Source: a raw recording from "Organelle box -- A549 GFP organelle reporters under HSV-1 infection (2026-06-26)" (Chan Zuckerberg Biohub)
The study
Live A549 human lung adenocarcinoma cells, each well carrying one GFP-tagged organelle marker, were left uninfected or infected with mCherry-tagged herpes simplex virus 1 (HSV-1) at MOI 3 and imaged on a spinning-disk confocal.

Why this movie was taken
It is one of 32 infected fields (wells B3, C3) filmed with this marker, alongside 9 uninfected fields (well A3), as part of a collection of organelle reporters under infection; it was not chosen for what it shows. Top left: GFP-tagged SLC3A2, a plasma membrane marker, as a maximum projection that may not span the cells' whole depth. Top right: label-free phase, one plane. Bottom left: the virus's mCherry, which fills infected cells, one plane. Bottom right: Hoechst (DNA), one plane. Seven frames, at 0, 3, 6, 9, 12, 15 and 18 h after virus was added; 0.352 µm per pixel. Cells can move, divide or detach unseen between frames. Fluorescence is shown with gamma 0.7 and fixed contrast, and the brightest parts can saturate; bleaching, drift and focus are uncorrected. Fields of one well may overlap and are not independent replicates.

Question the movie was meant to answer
What, if anything, changes in the plasma membrane marker, cell shape, viral mCherry and DNA stain over 18 h after virus is added, and when?

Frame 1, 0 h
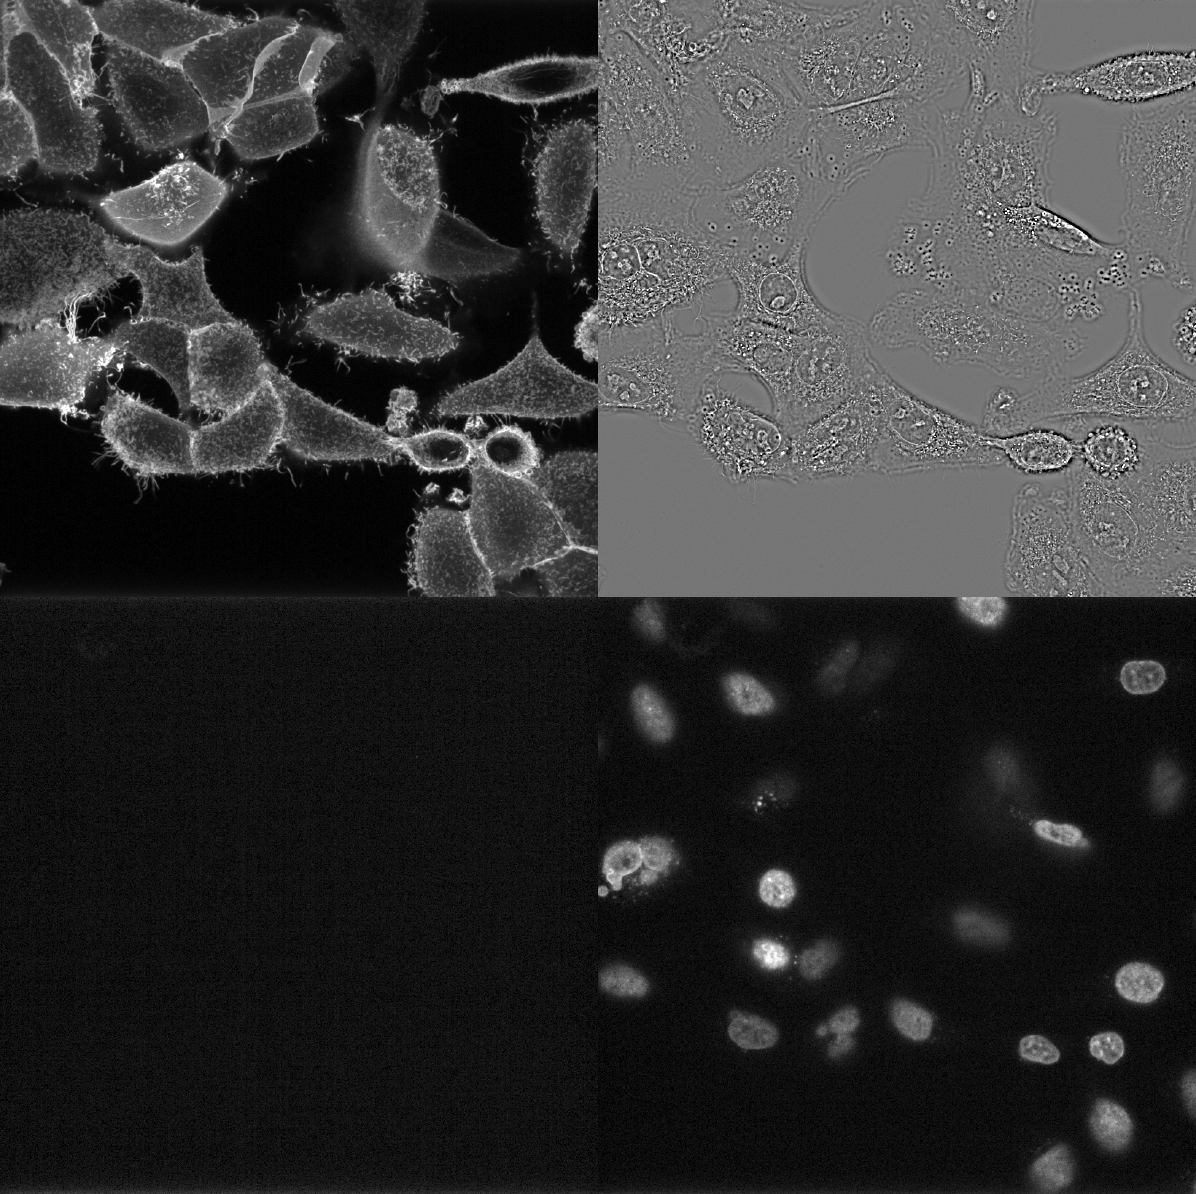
These A549 cells are lung epithelial tumour cells that carry GFP on SLC3A2 (CD98hc), a single-pass glycoprotein that escorts amino-acid transporters such as LAT1 to the surface and binds β1 integrins. The marker therefore outlines the plasma membrane. It coats the cell surfaces and is brightest along shared borders and in the fine protrusions fringing free edges, where membranes stack or fold in projection.

HSV-1 normally attaches to heparan sulfate, uses gD to engage nectin-1 or HVEM, and fuses its envelope with the cell. Capsids then travel to nuclear pores and release DNA for transcription and replication in the nucleus. The experiment asks how this takeover reshapes the cell surface, adhesion and chromatin; in other work, CD98hc has also been linked to HSV-1 nuclear egress.

At 0 h the cells show no detectable viral expression: mCherry is at background, as expected before viral genes are read, though that cannot reveal whether particles have already bound. Most cells are spread and adherent in loose patches, with nucleoli visible in phase and mostly smooth, oval Hoechst-stained nuclei. A few cells are already rounded or spindle-shaped, and some nuclei are lobed or accompanied by small DNA bodies. This variation predates any likely viral effect, so later rounding or nuclear distortion must be judged cell by cell.

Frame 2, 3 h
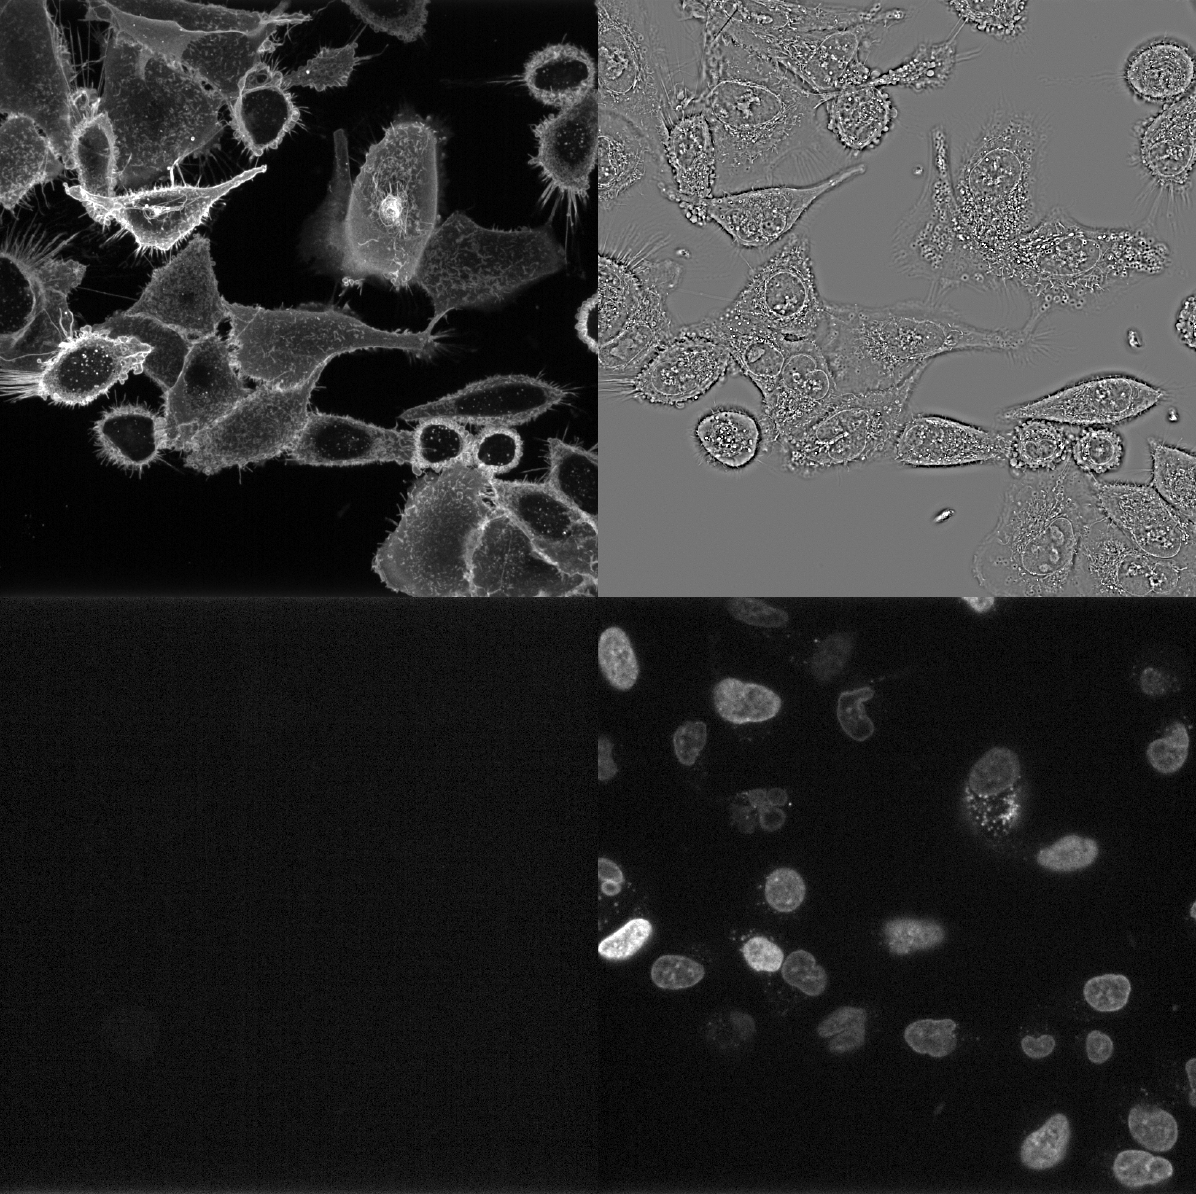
The cells are drawing in their edges and losing some of their spread. Several have become rounded or spindle-shaped, and the cell at the left edge has pulled back, leaving long SLC3A2-lined retraction fibres where membrane stays attached to the substrate. Other cells stay spread, and one in the central patch extends a long process, so the response is uneven. SLC3A2-covered area falls only from about 65% to 59% of the field, but uninfected fields expand over the same interval, which argues against imaging stress alone. Early HSV-1 signalling or gene expression could loosen adhesion through actomyosin and integrins, though something else in the inoculum or ordinary migration could contribute.

Viral mCherry is still at background in nearly every cell. The newly rounded cell at the patch's lower left may show the first faint signal, so most shape change precedes detectable reporter.

In the rounded cells SLC3A2 forms bright rims around dark centres containing puncta, probably endocytic vesicles; the projection now seems to cut through thicker cells, so this does not establish loss from the surface. Over the upper-central cell, SLC3A2-lined membrane has gathered into a bright whorl of threads, probably folded surface membrane. Nuclei show no uniform chromatin change, though several beneath retracting cells are indented or lobed; their crisper outlines may reflect focus.

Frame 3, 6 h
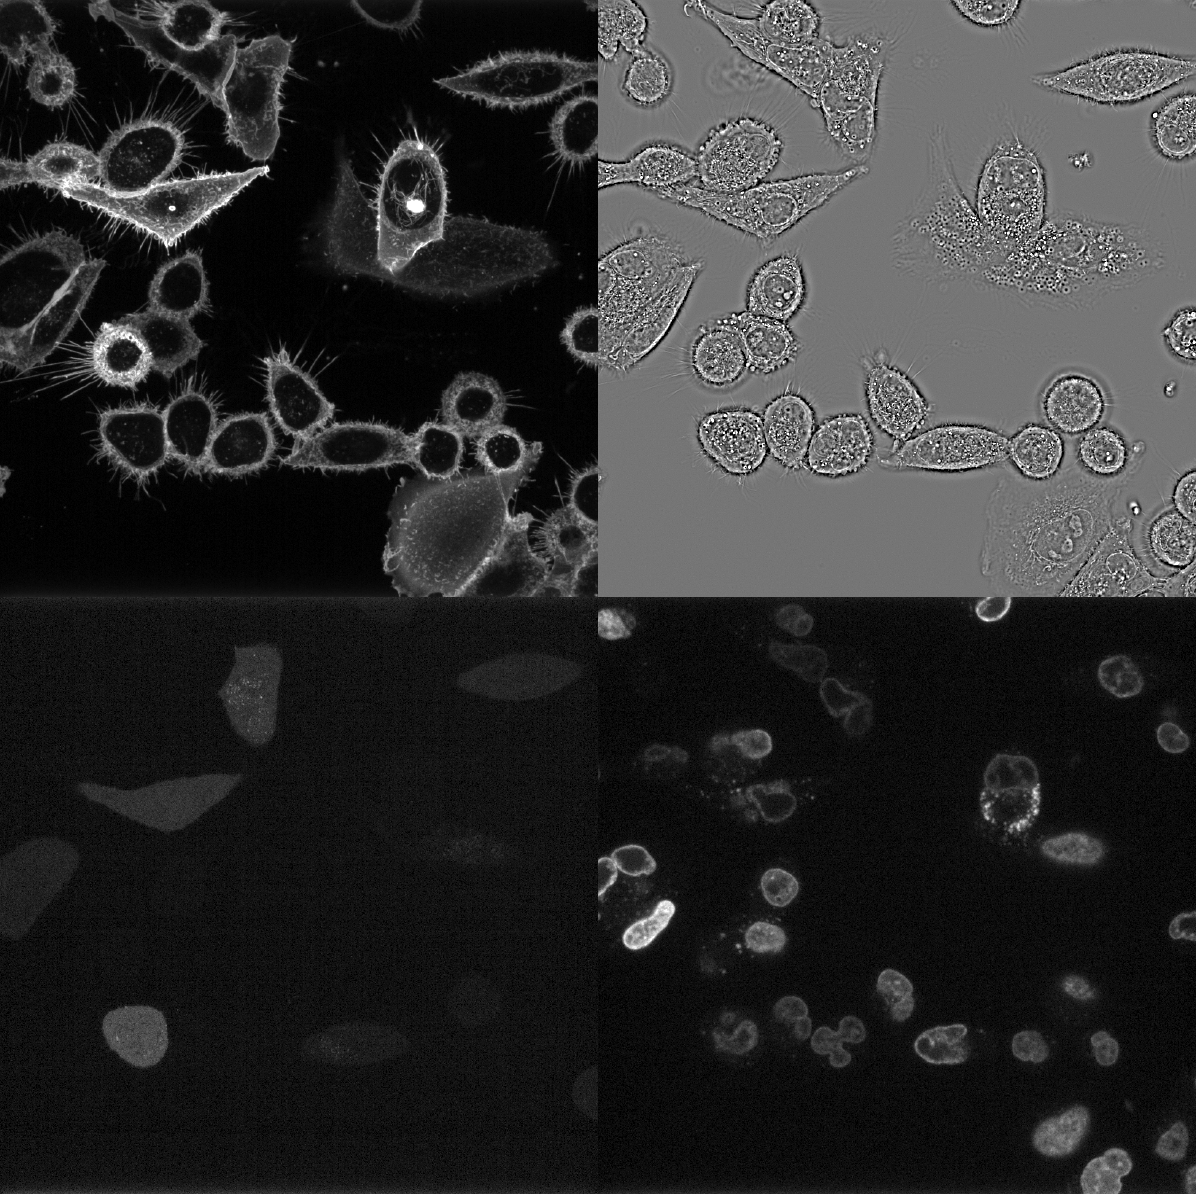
Viral gene expression has now become detectable: mCherry fills several cells at different strengths, so infection is progressing asynchronously. The brightest is the rounded lower-left cell that was faintly positive at 3 h, supporting that early call.

The central patch has come apart, with its flat cells contracting into separate ovals and the long process gone. SLC3A2-covered area drops from about 59% to 42% of the field, while uninfected fields keep spreading. Weakened integrin and cell–cell adhesion plus actomyosin tension probably drive this. Yet many rounded cells lack detectable mCherry, while a positive triangular cell stays angular, so rounding does not track the reporter. Pre-reporter infection or signals from neighbours could explain it; stress from imaging alone is unlikely, given the uninfected cells.

SLC3A2 remains strong on rims and the many fine fibres, giving no evidence of wholesale surface loss; the dark centres fit thicker cells only partly captured by the projection.

Several mCherry-positive nuclei now have Hoechst-bright rims and darker interiors, consistent with viral replication compartments pushing host chromatin outward. Uninfected nuclei show no such shift, so it accompanies infection, though one focal plane and a few similar mCherry-negative nuclei limit the reading cell by cell.

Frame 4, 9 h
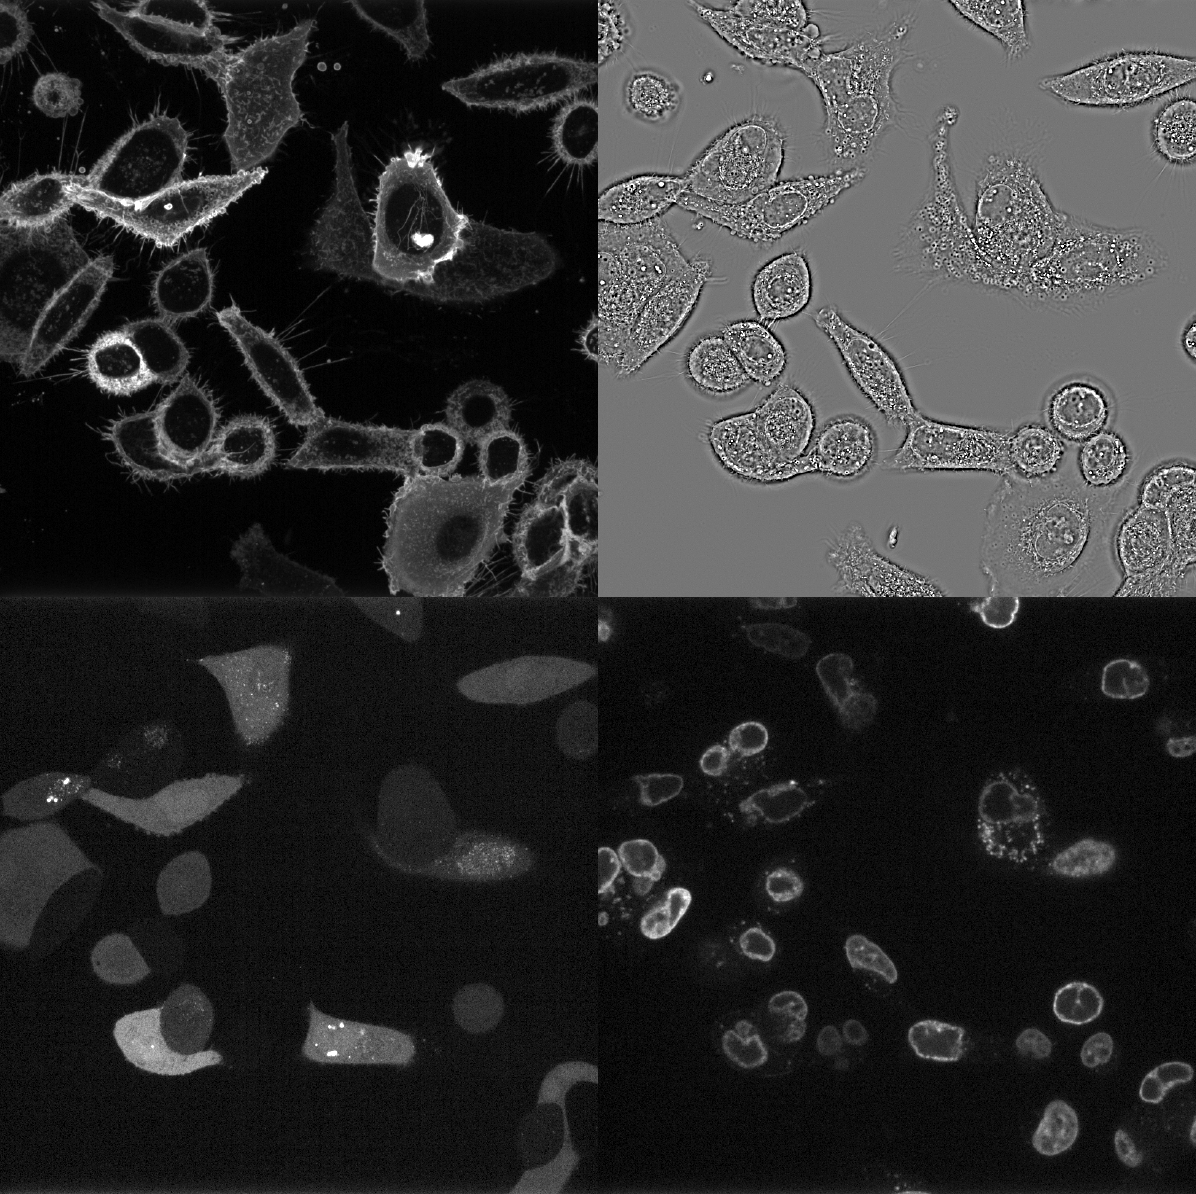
Viral expression is now reaching more of the field: mCherry has brightened in the cells already positive and become detectable in many more, including several still rounded ones. The leading lower-left cell remains among the brightest, so cells appear to follow similar courses with different delays.

Rounding is not one-way. The lower-left cell now curves around its neighbour, the positive spindle farther along has broadened into a block, and the upper positive cell has spread, while a cell without detectable mCherry has elongated. Renewed protrusion and adhesion probably drive this, so the earlier contraction cannot simply be read as progressive viral damage.

SLC3A2 still lines rims and fringes, and covers more of the faces of flattened cells, as expected when the projection captures thinner cells better.

More positive nuclei have Hoechst-bright rims and dim interiors, strengthening the case for chromatin displaced by replication compartments; the large flat, mCherry-negative cell keeps a more evenly filled nucleus. The reporter also takes on structure inside nuclei. Granules fill the dark interiors of both nuclei of the upper-left binucleate cell and lie over the flat cell's nucleus beside the upper-central cell, while bright bodies lie over the block-shaped cell's nucleus. These are probably sites of viral replication or capsid assembly, although an aggregating tagged protein could look the same.

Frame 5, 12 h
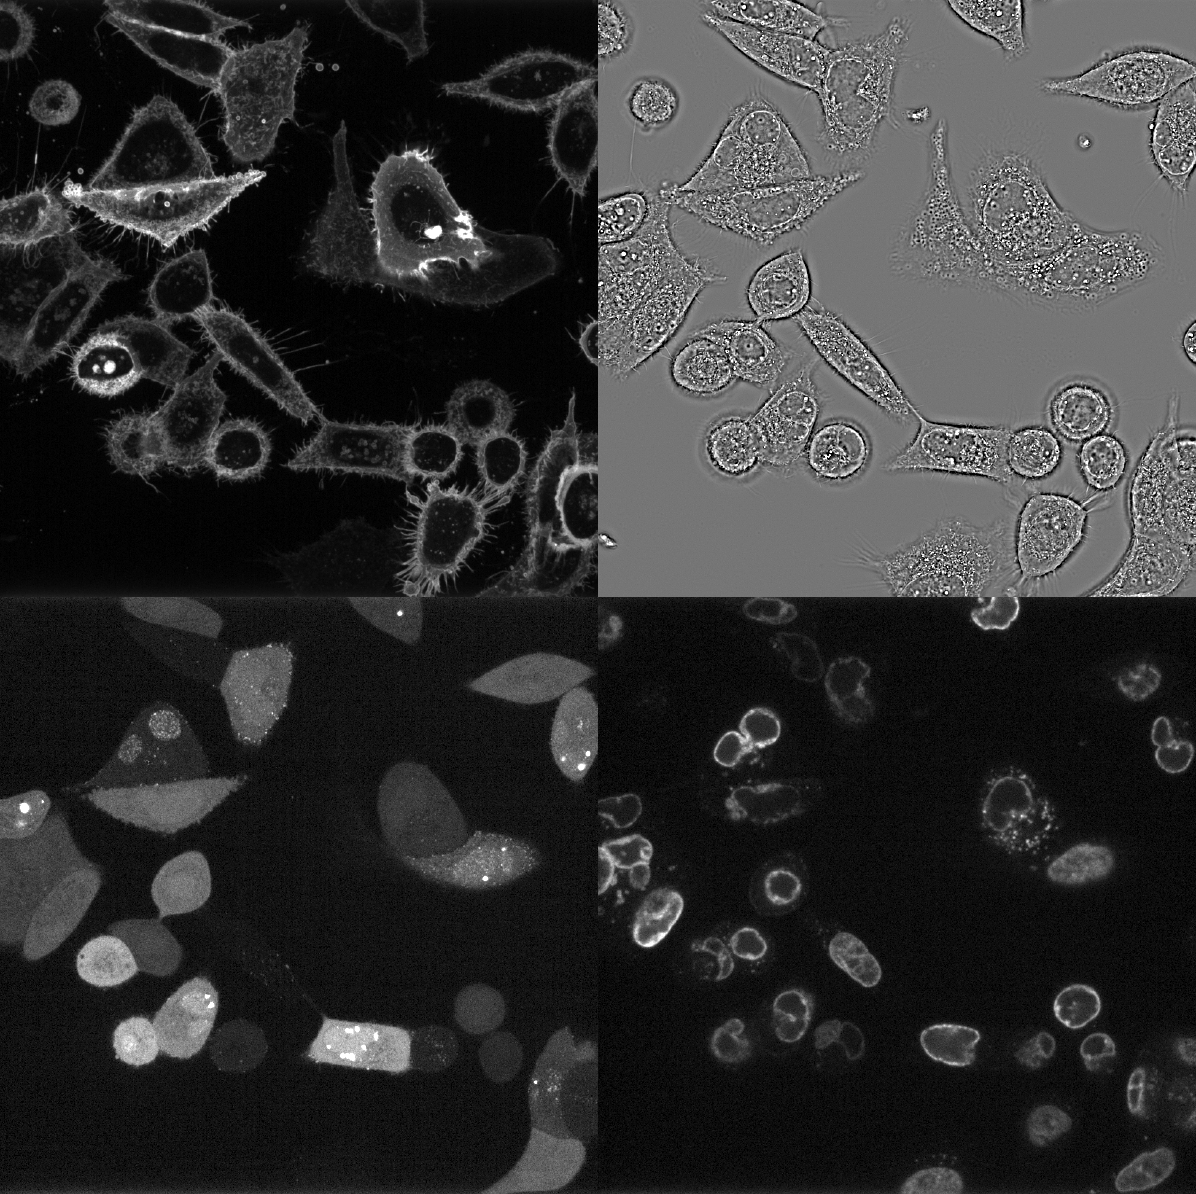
Infected cells are moving into heavier viral expression: mCherry brightens strongly in the lower-left group, and several rounded cells that were dark or barely positive now show it. The nuclear structures mature too. Granules become denser and brighter in both nuclei of the upper-left binucleate cell, large bodies persist over the block-shaped cell's nucleus, and a few larger bodies appear among the flat cell's granules and in the right-edge cell. Growing sites of viral replication or capsid assembly would explain this. The identity of the tagged protein is not given, however, and badly tagged capsid protein VP26 is known to aggregate in HSV-1-infected nuclei [PMC3432071].

Fine mCherry dots along the upper positive cell's edge, and on nearly unfilled neighbours of the block-shaped cell, could be viral particles, but this resolution cannot prove it.

Hoechst-rimmed, dark-centred nuclei are now common, supporting chromatin displacement; the right-edge cell's nucleus is already divided into two rimmed lobes.

The early bright crescent cell has retracted into a ball, whereas the binucleate cell has spread; the large flat, mCherry-negative cell has shrunk onto retraction fibres. SLC3A2 persists on rims, with larger internal bodies in one rounded cell, perhaps endocytosed membrane.

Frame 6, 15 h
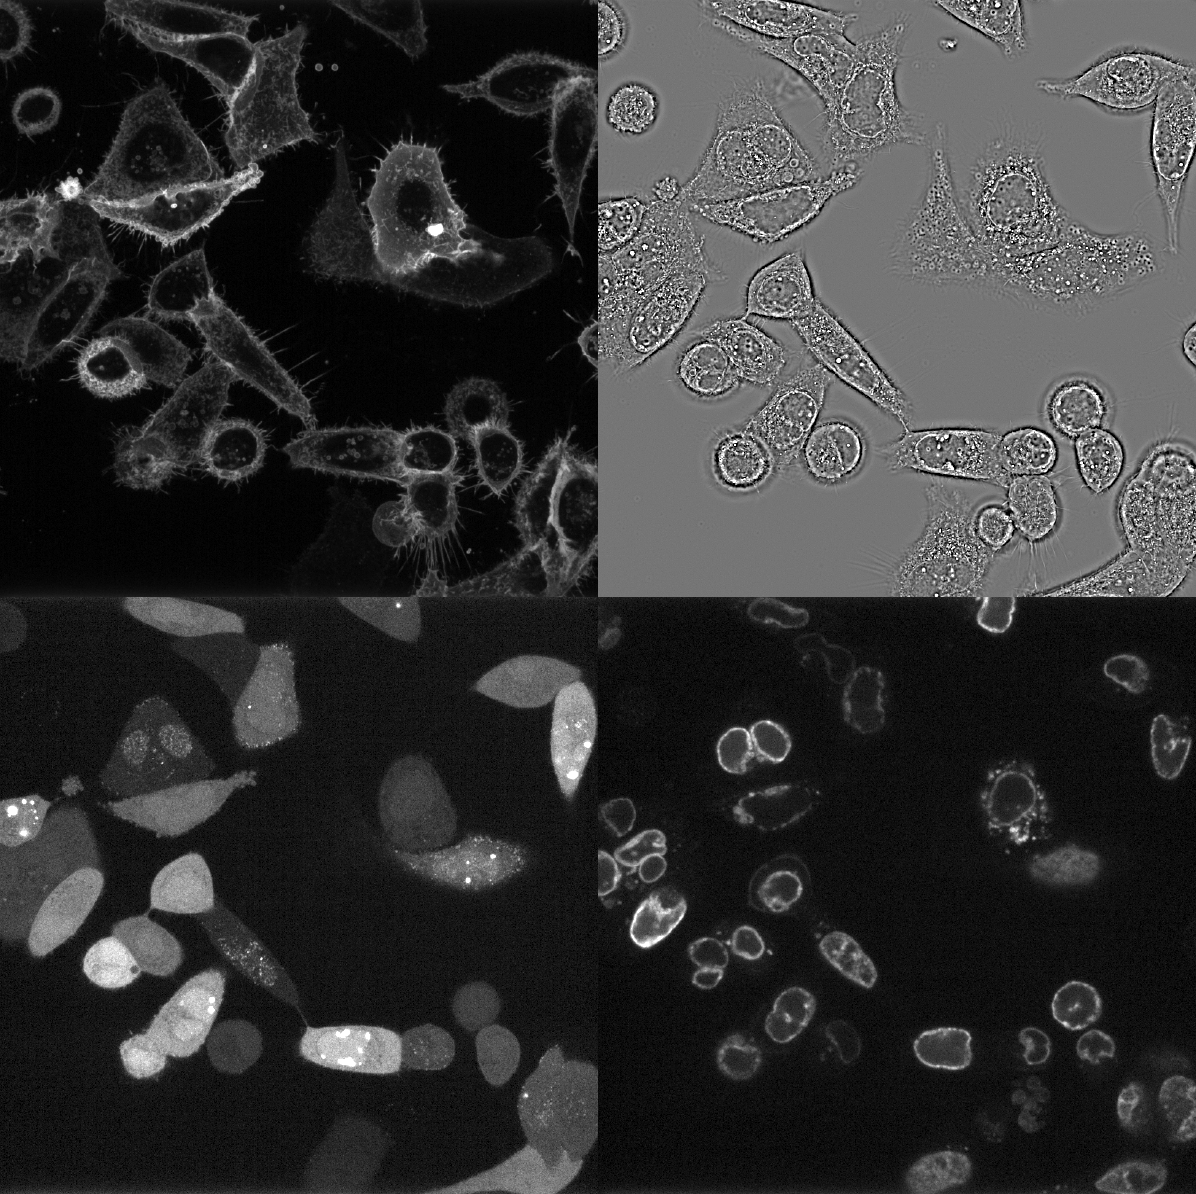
Infection is still recruiting late cells while the leaders hold near their plateau. The spindle beside the block-shaped cell, which held only fine mCherry dots at 12 h, now has a faint fill and many granules over its nucleus. This resembles the binucleate cell and fits assembling viral structures, though its chromatin remains mottled rather than rimmed. The flat cell at the lower edge, negative until now, also becomes faintly positive, while the right-edge cell brightens sharply as it elongates.

A spiky cell below the rounded group, without detectable mCherry, has shrunk; its evenly stained nucleus is now a cluster of dim lobes beside a smooth rounded body. This suggests apoptosis or failed mitosis, so damage need not follow reporter strength. The crescent-shaped cell under the binucleate one is blebbing at one tip, and has probably shed an mCherry- and SLC3A2-positive fragment at the other.

SLC3A2 still lines most cells. The large internal bodies noted at 12 h are largely gone, so they were transient, perhaps recycled or degraded.

